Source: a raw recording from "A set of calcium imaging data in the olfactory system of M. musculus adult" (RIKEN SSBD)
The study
In vivo two-photon GCaMP imaging of the adult mouse olfactory system (sensory neuron cell bodies, their axon terminals in glomeruli, and mitral/tufted cells), comparing activity during nasal airflow and during odors at several dilutions.

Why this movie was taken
It is one of a series pairing guaiacol or acetophenone with periodic or continuous airflow. Here, from the file label, guaiacol 1:1000 with continuous airflow instead of sniff pulses; the odor itself may be pulsed. The structures are inferred to be mitral/tufted cell dendrites in glomeruli; GCaMP variant not recorded. Both panels show the same 509 x 24 µm strip (0.66 µm per pixel, enlarged 3x). Top: fluorescence, fixed contrast, lightly smoothed. Bottom: dF/F against the mean of 47-52 s, 4 µm blur: black no change, red +30%, yellow +80%, white +150% or more, blue -25%, cyan -50%. Each of 207 frames averages 3 scans, 0.106 s apart, covering 47.0-68.8 s of a 76 s recording. Stimulus times are not recorded; odor onset at about 54 s is inferred from sampled trials of the series. No motion or bleaching correction; detector offset not subtracted, and the thin strip shows little surrounding tissue.

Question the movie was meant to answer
Does calcium in this strip change around odor delivery under continuous airflow, and if so where, when and in which direction?

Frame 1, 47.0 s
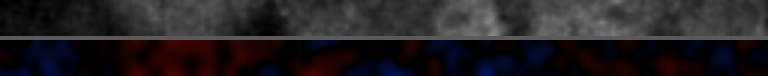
Mitral and tufted cells, the output neurons of the olfactory bulb, are probably what is filmed here, through their apical dendritic tufts in glomeruli. Each glomerulus gathers axons from sensory neurons that express the same odorant receptor. Their glutamate depolarises the tufts, and calcium entering through receptors and voltage-gated channels brightens GCaMP. Periglomerular and other local interneurons inhibit both axon terminals and tufts, so calcium can also fall below its resting level. In other work, many mouse sensory neurons also respond to nasal airflow itself, so sniffing adds rhythmic drive; continuous airflow removes that pulsing and tests how guaiacol acts on a steady background.

The tissue appears to be at rest before odor. GCaMP fluorescence is moderate in broad patches tens of micrometres across, separated by darker gaps, as expected for neighbouring glomeruli cut by a thin strip; one patch has a brighter rim around a dimmer centre. Calcium sits slightly above baseline across one broad patch near one end, while elsewhere small rises and dips are intermixed. The broad rise could be spontaneous or airflow-driven activity; the scattered ones are probably noise. This moment lies inside the baseline window, so neither counts as an odor response.

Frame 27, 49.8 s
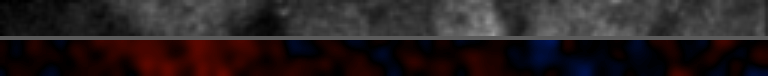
The glomeruli are still in their pre-odor state, but at least one is not quiet. The broad patch near one end fluctuates around baseline: its average calcium was up about 4% at 47.0 s, dipped within half a second, rose to about 8% near 48.0 s, stayed within about 4% of baseline for more than a second, and is up about 8% again now. The rise seen earlier was therefore one of several brief fluctuations, not a sustained elevation.

Because the two halves of the patch change together, this is probably shared input to one glomerulus rather than pixel noise: spontaneous sensory-neuron firing, or bursts that electrically coupled mitral and tufted dendrites share, as known from slices. The ring-shaped patch also brightened by about 6% shortly before 48.0 s, but the glomeruli otherwise vary largely independently, and their outlines stay in place. That argues against one drive common to all of them and against breathing-related tissue movement. This flicker sets the size an odor response must exceed.

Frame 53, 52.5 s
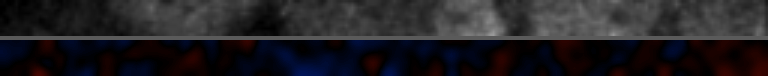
The glomerulus with the flickering calcium has settled at baseline for now. Its last burst ended quickly: the shared rise of about 8% near 49.7 s was gone by 50.2 s. A fall within half a second fits a brief volley of input or dendritic spiking that stopped, after which pumps and exchangers cleared the calcium. Sustained drive from the continuous airflow would have held it up. Its calcium then sagged a few percent, to about −6% near 51.8 s, and has stayed within about 2% of baseline since 52.0 s. A dip so small and short is no larger than the earlier rises, so it is better read as part of the same flicker than as inhibition.

The other glomeruli show only weak, patchy dips and rises that change place from moment to moment, including a faint dip just across the dark gap at 52.5 s. None exceeds the earlier flicker, so there is no sign of an odor response yet, as expected before the inferred onset near 54 s.

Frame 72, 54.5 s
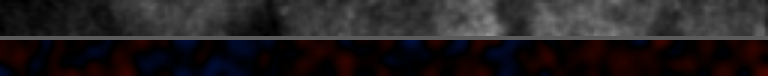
The glomeruli show no odor response yet, although the inferred onset has just passed. The broad glomerulus near one end is flickering again: its calcium is about 3% up at 53.1 s, about 4% below baseline at 53.6 s, up about 6% at 54.0 s and back near baseline by 54.2 s. Nothing here is larger than the fluctuations seen since the start.

At 53.9 s calcium dips about 5% in the ring-shaped glomerulus while this one rises, which argues against a single drive common to all glomeruli. Brief local input or bursting remains plausible, but reversals this fast, within about 0.3 s, approach the limit of GCaMP kinetics, so noise or slight movement may contribute. The large glomerulus beside the ring is 2-3% up at 54.2 and 54.5 s, still within earlier flicker.

If guaiacol is already flowing, it probably still has to reach the epithelium, dissolve in mucus and trigger the sensory neurons' cAMP cascade before their axons can excite the tufts.

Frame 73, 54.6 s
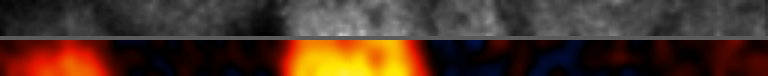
The tufts of two glomeruli have probably begun to respond to guaiacol, the first change far above the resting flicker. Calcium jumps by up to about 80% across a roughly 95 µm stretch in mid-strip, and by about 30-50% in the dim glomerulus at one end. Both go from baseline to strongly active within one 0.1 s frame, which suggests a synchronous volley of sensory-axon glutamate, amplified by dendritic spikes and calcium channels. A similar onset suggests similar arrival times, though 0.1 s sampling could hide small differences.

The strong rises stop sharply at the glomerular edges. The glomerulus between the two stays near baseline, as does the ring-shaped one; the glomerulus at the opposite end may be joining weakly, up about 5%, and no clear inhibition is present. This selectivity fits distinct receptor inputs and argues against movement or a general airflow effect. A less-raised pocket in the stronger responder may reflect uneven dendrites or input. The dim glomerulus's relative rise may be underestimated because detector offset remains.

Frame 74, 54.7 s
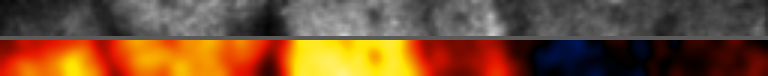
Guaiacol is recruiting glomeruli in sequence. The glomerulus between the two early responders, at baseline one frame ago, now has calcium up about 50-60% across most of its width, and the ring-shaped glomerulus has begun a weaker rise of about 20-35%, strongest at its far rim. The early responders are still climbing. The quiet of the middle glomerulus at 54.6 s was therefore a matter of timing, not evidence that its receptor ignores guaiacol.

The middle glomerulus rises throughout rather than from its edges inward, and the gap beside the strongest responder stays much lower. That argues against scattered light or calcium activity spreading from neighbours. Its sensory neurons probably reached threshold later, through lower receptor affinity or later odor arrival, though local inhibition could also delay its tufts.

Beyond the ring, the adjacent glomerulus shows a dip of only a few percent, which could be flicker or early lateral inhibition. The last glomerulus, at the far end, is weakly up by about 6%, small but above its own resting flicker, so the response remains selective in strength.

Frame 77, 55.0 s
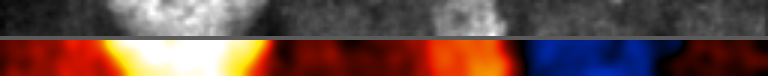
The glomeruli have diverged within 0.3 s, so guaiacol is evoking a sequence of bursts rather than one shared rise. The two first responders are already falling: calcium in the mid-strip one drops from about 85% to 10% above baseline, and the dim one to about 20%. Such a fast fall needs the drive to stop, through the end of an odor pulse, periglomerular or presynaptic inhibition, or both, with pumps clearing the calcium.

The glomerulus between them passes 150% across its core within a frame and stays there. Starting later yet responding most argues against my suggestion that its receptor simply has low affinity; early inhibition followed by regenerative dendritic bursting, or later odor arrival, fits better. The ring-shaped glomerulus climbs more slowly, to about 45%, and holds. The far-end glomerulus stays weakly raised, by about 7%.

Beyond the ring, the dip I thought might be flicker has deepened step by step to about −12% across a whole glomerulus. That is beyond resting flicker and looks like real suppression of tonic activity. Lateral inhibition could cause it, but so could reduced sensory input: in dual imaging elsewhere, suppressed mitral/tufted calcium nearly always came with reduced glutamate in the same glomerulus [PMC8059884].

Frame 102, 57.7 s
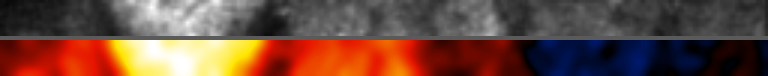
Guaiacol drives a regular train of bursts, with slower changes riding on it. The mid-strip first responder was pausing at 55.0 s, not switching off: its tufts fire again about every 0.6 s, near 55.2, 55.8, 56.4, 57.0 and 57.6 s, with peaks shrinking from about 55% to 40% and troughs near baseline. Adaptation of the sensory neurons or growing feedback inhibition probably trims the peaks. The even spacing suggests a paced input, most simply odor arriving in pulses. Resting breathing in anesthetized rodents is usually faster, 2-4 Hz [PMC7378796], and the glomeruli showed no such rhythm before odor, so residual breathing is less likely.

The strongest glomerulus joins every cycle but never empties: its calcium swings between roughly 80% and 150%. The dim one follows the same cycle between about 12% and 40%.

The ring-shaped glomerulus declines from about 50% to 13% with a shallow ripple at the same pace, perhaps through sensory adaptation or growing inhibition. Beyond it, suppression lasts throughout but is also rhythmic, near −10 to −13% while the strongest glomerulus is high and −3 to −9% at its troughs.

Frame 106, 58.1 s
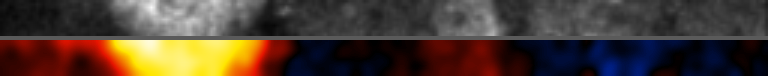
The glomeruli are ending another guaiacol-evoked burst one after the other, with glomerulus-specific delays inside a shared cycle. The mid-strip glomerulus leads: its calcium is already easing at 57.8 s and slides from about 35-40% to baseline by 58.1 s. The strongest holds near or above 150% at 57.8-57.9 s, then drops to about 95%. The dim one peaks with it near 40% and falls to about 12%.

The mid-strip glomerulus also led the strongest one at onset, so their order probably reflects stable differences in input or local inhibition. In other mice, mitral and tufted cells differ in latency and duration by more than their sensory input explains [PMC6597857]. A fall this fast across the whole tuft suggests drive nearly stops there, while in the strongest glomerulus drive lasts longer or leftover calcium is still clearing. Pulsed odor is the likeliest pacemaker of the cycle.

The ring-shaped glomerulus barely changes, near 11-16%. Beyond it, suppression is about −10% during the surge and halves as the surge ends, as in earlier cycles, so it follows the bursts; lateral inhibition or pulsed loss of that glomerulus's own input could explain this.

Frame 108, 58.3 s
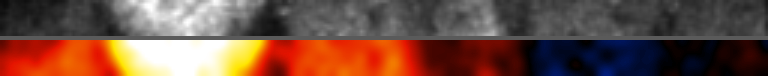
The glomeruli are launching another guaiacol-evoked burst in the same order as the last one, which supports a shared cycle with glomerulus-specific delays. The mid-strip glomerulus fires first: its calcium jumps from baseline to about 27% across the whole tuft at 58.2 s, while the strongest and dim glomeruli are still at their troughs. One frame later those two surge together, to near 150% in the core of the strongest and about 36% in the dim one, as the mid-strip one reaches about 40%.

Mid-strip bursts have begun every 0.60 s since 54.6 s. Breathing in anesthetized rodents is usually faster, 2-4 Hz [PMC7378796], and paired trials in this series use one artificial sniff per 0.6 s, so pulsed odor probably sets this pace; a network rhythm is less likely to match it exactly. The dim glomerulus started with the mid-strip one at odor onset but now follows it by nearly 0.1 s, so only the mid-strip one's lead looks stable.

The ring-shaped glomerulus lifts slightly, from about 8% to 12%, joining late and weakly. Beyond it, suppression nearly vanishes at 58.2 s and returns to about −5% with the surge, again a burst-linked dip.

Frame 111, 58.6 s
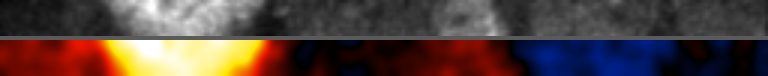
The glomeruli are ending this guaiacol burst in the order they began it, completing one cycle of excitation. The mid-strip glomerulus falls first and steadily, from about 40% at 58.3 s to near baseline at 58.6 s, reaching half its peak almost 0.2 s before the strongest one does. Calcium clearing this fast suggests its tufts lose nearly all drive, through inhibition, the end of an odor pulse in their sensory input, or both.

The strongest glomerulus stays near or above 150% until 58.5 s and only starts easing at 58.6 s, with its true peak hidden by the display limit. The dim one sags to about 18%. Their drive probably arrives later or outlasts the mid-strip one's.

The ring-shaped glomerulus crests near 15% about 0.1-0.2 s after the mid-strip peak, so it rides the same cycle weakly and late. Beyond it, suppression deepens from about −5% to −10% as the strongest glomerulus stays high and the mid-strip one falls silent. If lateral inhibition causes it, the mid-strip glomerulus is an unlikely source, though slow indicator decay could add lag, and a pulsed drop in its own input would look the same.

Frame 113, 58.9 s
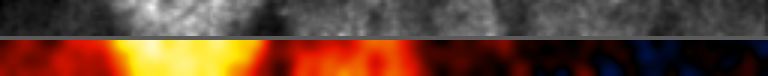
The glomeruli start another guaiacol-evoked cycle, with the mid-strip one leading again. Its tufts stay silent at 58.7 s while the strongest glomerulus falls to about 85%. One frame later their calcium jumps to about 35-40% across the whole glomerulus, while the strongest and dim ones have only begun to lift from their troughs. The previous such jump was at 58.2 s, so this cycle again took about 0.6 s. A repeated abrupt start fits a fresh volley of sensory glutamate, probably set by the next odor pulse, with a network rhythm a weaker alternative.

Beyond the ring, suppression collapses from about −10% to near zero by 58.7 s, just before the mid-strip burst, as it also did at the last trough. Its glomerulus therefore regains resting calcium between bursts instead of being held down. Lateral inhibition following the strongest glomerulus's activity is plausible, but a pulsed fall in its own sensory input could produce the same match. The ring-shaped glomerulus stays weakly raised, near its own trough at about 6%.

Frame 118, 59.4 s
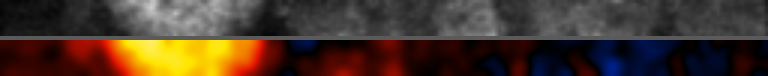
The glomeruli complete another guaiacol-evoked cycle, again staggered. The mid-strip one peaks near 40% at 59.0 s, then falls steadily to just below baseline by 59.3 s. The strongest jumps to near or above 150% at 59.0 s, stays there through 59.2 s and eases to about 75% by 59.4 s. The dim one peaks with it, then fades. Mid-strip calcium therefore clears while the strongest tufts are still driven, pointing to glomerulus-specific timing of input or inhibition. The mid-strip lift to about 8% at 59.4 s exceeds its resting flicker and comes 0.6 s after the last onset, so the next burst is probably starting there first.

Beyond the ring, suppression returns across one sharply bounded glomerulus: near zero at 58.9 s, about −4% at 59.0 s, −10% at 59.1-59.2 s, then weaker. This repetition makes a cyclic dip more convincing than flicker. Lateral inhibition recruited by the strongest glomerulus could produce it, as could a pulsed drop in that glomerulus's own sensory input. The ring-shaped glomerulus crests at about 10% at 59.1-59.2 s and fades to near baseline at 59.4 s.

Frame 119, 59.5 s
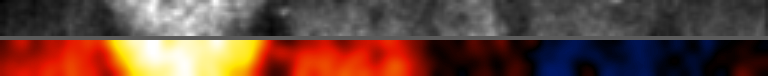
The glomeruli launch another guaiacol-evoked burst, with the mid-strip one only slightly ahead. Within one frame calcium rises from about 8% to 33% across the mid-strip glomerulus, from about 75% to 120% in the strongest, and from roughly 10% to 29% in the dim one. The last mid-strip jump was about 0.6 s ago, so the rhythm holds, and a synchronous volley of sensory glutamate is the likely trigger.

The faint mid-strip lift at 59.4 s was the start of its burst, which leads the strongest one by less than 0.1 s, a difference close to the sampling interval. How the three-scan averages fall on the cycle can therefore hide or exaggerate the lead from one burst to the next.

Beyond the ring, suppression begins to deepen again, to about −5%, having weakened to about −3% at the trough. The ring-shaped glomerulus is only about 4% up; its weak bursts have been running later than the others, so it is too early to say whether it receives this volley.

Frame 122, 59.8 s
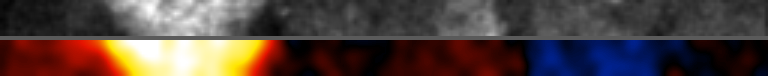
The glomeruli end this guaiacol-evoked burst at different times although they began it almost together, so much of the stagger comes from how long each is driven, not only from start delays. The mid-strip glomerulus peaks at once, and its calcium slides from about 33% to near baseline by 59.8 s. The strongest keeps climbing to near or above 150% at 59.6-59.7 s and only then eases. Slow indicator decay cannot explain a continued rise, so its tufts probably receive longer input or resist feedback inhibition. The dim glomerulus peaks near 35% at 59.6 s, then falls to about 16%.

Beyond the ring, suppression fills one sharply bounded glomerulus, reaching about −10% at 59.6-59.8 s, and persists as the mid-strip one goes silent. That again fits lateral inhibition following the strongest glomerulus, with a pulsed loss of its own input still possible. The ring-shaped glomerulus climbs to about 9% by 59.8 s while its mid-strip neighbour is empty, so it does join the volley, late and weakly.

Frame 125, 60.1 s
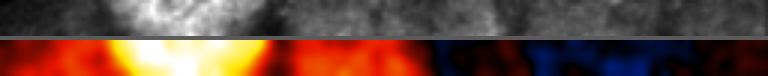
The glomeruli pass through a full trough and launch the next guaiacol-evoked burst, with the mid-strip one leading by almost a frame again. Its calcium dips to about −4% at 59.9 s, then rises to 20% at 60.0 s and 35% at 60.1 s. The strongest glomerulus eases to about 80% and rebounds to about 130% only at 60.1 s, when the dim one also lifts to about 27%. Mid-strip onsets remain 0.6 s apart, ten of them since 54.6 s, as expected if pulsed odor paces them.

The mid-strip dip is close to resting flicker, so it shows only that its tufts keep no excess calcium between volleys; a loss of resting drive as well is possible but not established. The peaks have fallen from nearly 90% in the first burst to 35% now, so this glomerulus is adapting or meeting growing inhibition.

Beyond the ring, suppression lifts fully by 60.0 s and returns to about −5% with the strongest glomerulus's surge. That supports their link without separating lateral inhibition from a shared pulse. The ring-shaped glomerulus is at baseline, at the start of what has been a late, weak cycle there.

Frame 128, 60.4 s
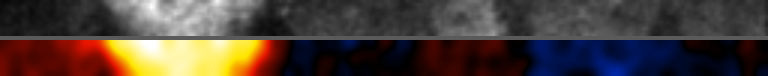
The glomeruli end this guaiacol-evoked burst in the now familiar order. Mid-strip calcium falls from its 60.1 s peak of about 35% through 25% and 11% to baseline at 60.4 s. A drop this quick is near the limit of fast GCaMP variants, so drive to its tufts probably stops almost as soon as they peak. The strongest glomerulus instead climbs to near or above 150% at 60.2-60.3 s before easing, and the dim one peaks near 30% and sags to about 14%, again pointing to longer input or weaker feedback inhibition there.

The ring-shaped glomerulus lifts to about 6% as its mid-strip neighbour goes silent, as it did at 59.8 s. Taken alone this is close to flicker, but the same late crest in successive cycles makes weak, delayed participation likely.

Beyond the ring, suppression fills the glomerulus at 60.2 s, reaches about −9% at 60.3 s and persists as the strongest one eases. That timing fits lateral inhibition plus slow indicator kinetics, without excluding a pulsed loss of input.

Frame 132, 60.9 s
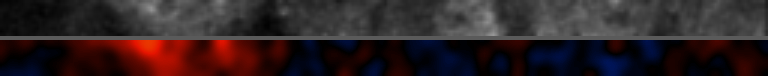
The glomeruli miss their next burst, so the guaiacol response is probably ending about six seconds after it began. Mid-strip onsets came every 0.6 s, most recently at 60.0 s, so another was due near 60.6 s. Instead its calcium stays within a few percent of baseline through 60.9 s. The end of the odor pulses is the likely cause: after ten volleys, the sensory neurons receive no further odor.

The strongest glomerulus decays from about 110% to 17% without rebounding, halving roughly every 0.15-0.2 s, as pumps clear calcium and GCaMP releases it. A decay this smooth means its earlier 75-90% troughs could be leftover calcium cut short by the next volley, so lasting drive between bursts need not be assumed. Uneven clearing, with one pocket still near 30% and others nearly at baseline, may reflect different dendrites. The dim glomerulus also reaches baseline.

Beyond the ring, suppression fades to near zero by 60.7 s, as expected whether lateral inhibition fades with its source or pulsed odor stops reducing that glomerulus's own input.

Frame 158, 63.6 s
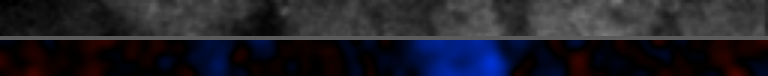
The guaiacol response has given way to slow, glomerulus-specific suppression. The strongest glomerulus reaches baseline by 61.1 s, then dips about 5-8% below it through 63.4 s, more on the side toward the mid-strip one, and has partly recovered by 63.6 s. Calcium-activated potassium currents or a post-odor pause in sensory firing could cause this undershoot. No burst appears in any glomerulus, which supports odor offset.

The ring-shaped glomerulus, only moderately and briefly excited during odor, instead sinks steadily from about −5% at 61.3 s to about −14% at 63.6 s. Because the strongest glomerulus is itself silent, direct lateral inhibition from it is unlikely; reduced tonic sensory drive or lasting local inhibition fits better. Its sharp border and steady neighbours argue against general bleaching, though a slight focus shift is possible.

Beyond the ring, a slight dip of about 4% lingers until about 62.0 s and then gives way to a rise of 2-4%, so its suppression ends soon after the odor response.

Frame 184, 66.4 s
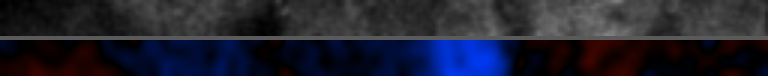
The ring-shaped glomerulus remains suppressed more than five seconds after the bursts stopped. Its calcium is near −14% at 63.6 s, eases briefly to about −12% at 64.4 s, then sinks to about −18 to −20% by 66.4 s. That long outlasts GCaMP decay and a burst afterhyperpolarisation. More likely its tonic drive has dropped, through sensory neurons firing less after odor or long-lasting GABA-B or dopamine inhibition of their terminals; in dual imaging elsewhere, mitral/tufted suppression during odor nearly always came with reduced glutamate input [PMC8059884]. The same glomerulus sinks after guaiacol in a repeat trial but not after acetophenone, which makes focus drift an unlikely explanation.

Beyond the ring, the two glomeruli suppressed or barely excited during odor sit a few percent above their pre-odor level and fluctuate up to about 7-8%; the end one peaks near 64.6 s, returns near baseline at 65.0 s and rises again by 65.4 s. Their activity argues against general bleaching or a global loss of airflow drive.

The strongest glomerulus is mostly within 3% of baseline, with brief dips to about −5%, so its undershoot has largely recovered.

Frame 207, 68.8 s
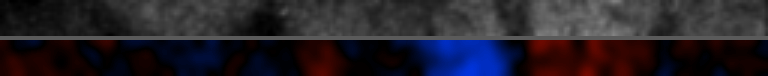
The ring-shaped glomerulus is still suppressed when the clip ends, about eight seconds after the last guaiacol burst, while the strongest and mid-strip glomeruli have returned to resting flicker. Its calcium holds near −18% at 66.9 s, eases briefly to about −15% at 67.2 s, reaches −20% near 68.2 s and ends near −16%. The suppression has therefore stopped deepening, which argues against bleaching or steady focus drift, though a lasting small focus shift remains possible. Reduced sensory-neuron firing or prolonged presynaptic inhibition of their terminals are still the likeliest causes.

The strongest and mid-strip glomeruli stay within a few percent of baseline with only patchy changes, so the undershoot in the strongest one has ended. Beyond the ring, spontaneous activity continues around a level slightly above baseline: calcium is up about 4% near 66.9 s, dips to about −3% at 67.2 s and rises to about 7% at the end.

Guaiacol thus evoked rhythmic excitation, rhythmic suppression during odor and lasting suppression afterward, each confined to particular glomeruli.

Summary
Sensory axons excite mitral and tufted cell tufts within receptor-specific glomeruli, while local interneurons restrain both partners. The imaged structures are inferred to be these tufts. Before odor, the glomeruli showed only brief flickers of up to about 8%. At 54.6 s the mid-strip and dim end glomeruli switched on within one 0.1 s frame. The glomerulus between them followed at 54.7 s and passed 150% by 54.8-55.0 s, becoming the strongest responder. The ring-shaped glomerulus rose to about 45-50%, then faded with a weak, late ripple. Beyond it, one glomerulus dipped to about −12%, deepest during bursts and lifting between them, and the far-end one rose weakly at onset. From 54.6 to 60.0 s the excited glomeruli began ten bursts, one every 0.60 s. Mid-strip peaks shrank from nearly 90% to 35%, and its calcium cleared first, while the strongest glomerulus stayed high longer. No burst followed, and excitation decayed by about 61.1 s. The ring-shaped glomerulus then sank below baseline, reaching about −20% near 66.4 s, and remained suppressed at 68.8 s. The others returned to near baseline.

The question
Yes: calcium changes strongly, in both directions, glomerulus by glomerulus. Excitation starts at 54.6-54.7 s, with the mid-strip, dim and strongest glomeruli carrying it in bursts until about 60.9 s. The ring-shaped glomerulus rises early and falls below baseline afterward (68.8 s). Its neighbour beyond is suppressed during the response (58.6 s) and recovers. A repeat guaiacol trial shows the same pattern, while acetophenone, under the same airflow, suppresses the strongest glomerulus and excites the one beyond the ring, so the pattern depends on the odor. Stimulus times and breathing were not recorded, and there is no odor-free trial. Negative sizes are approximate because detector offset was not subtracted and a small focus shift is possible.

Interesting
1. Bursts recur every 0.60 s despite continuous airflow. The rhythm is absent before and after odor and returns at the same pace in the other trials, where artificial sniffs are also 0.6 s apart. Pulsed odor delivery is therefore likelier than residual breathing, which in anesthetized rodents runs at 2-4 Hz [PMC7378796], or a network rhythm. Confidence is good but indirect. Record odor concentration and respiration, then vary the pulse interval.

2. The mid-strip glomerulus starts up to about 0.1 s before the strongest one and falls to half its peak about 0.2 s earlier. Receptor kinetics or feedback inhibition may set this; elsewhere mitral/tufted latencies and durations vary more than their sensory input [PMC6597857]. The different offsets are well supported; the start delays sit near the sampling limit. Image faster, record axon terminals and tufts together, and block GABA receptors locally.

3. The ring-shaped glomerulus switches from excitation to suppression lasting at least seven seconds. Under pulsed airflow before odor it is the most airflow-driven in the strip, and its airflow rhythm is weaker after guaiacol, so it may lose tonic airflow-evoked input. Reduced sensory firing, or GABA-B or dopamine inhibition of the terminals, could do this. Confidence is moderate to good, since it recurs in a repeat trial but not after acetophenone. Image the sensory terminals and apply receptor antagonists, with a calcium-independent reference.

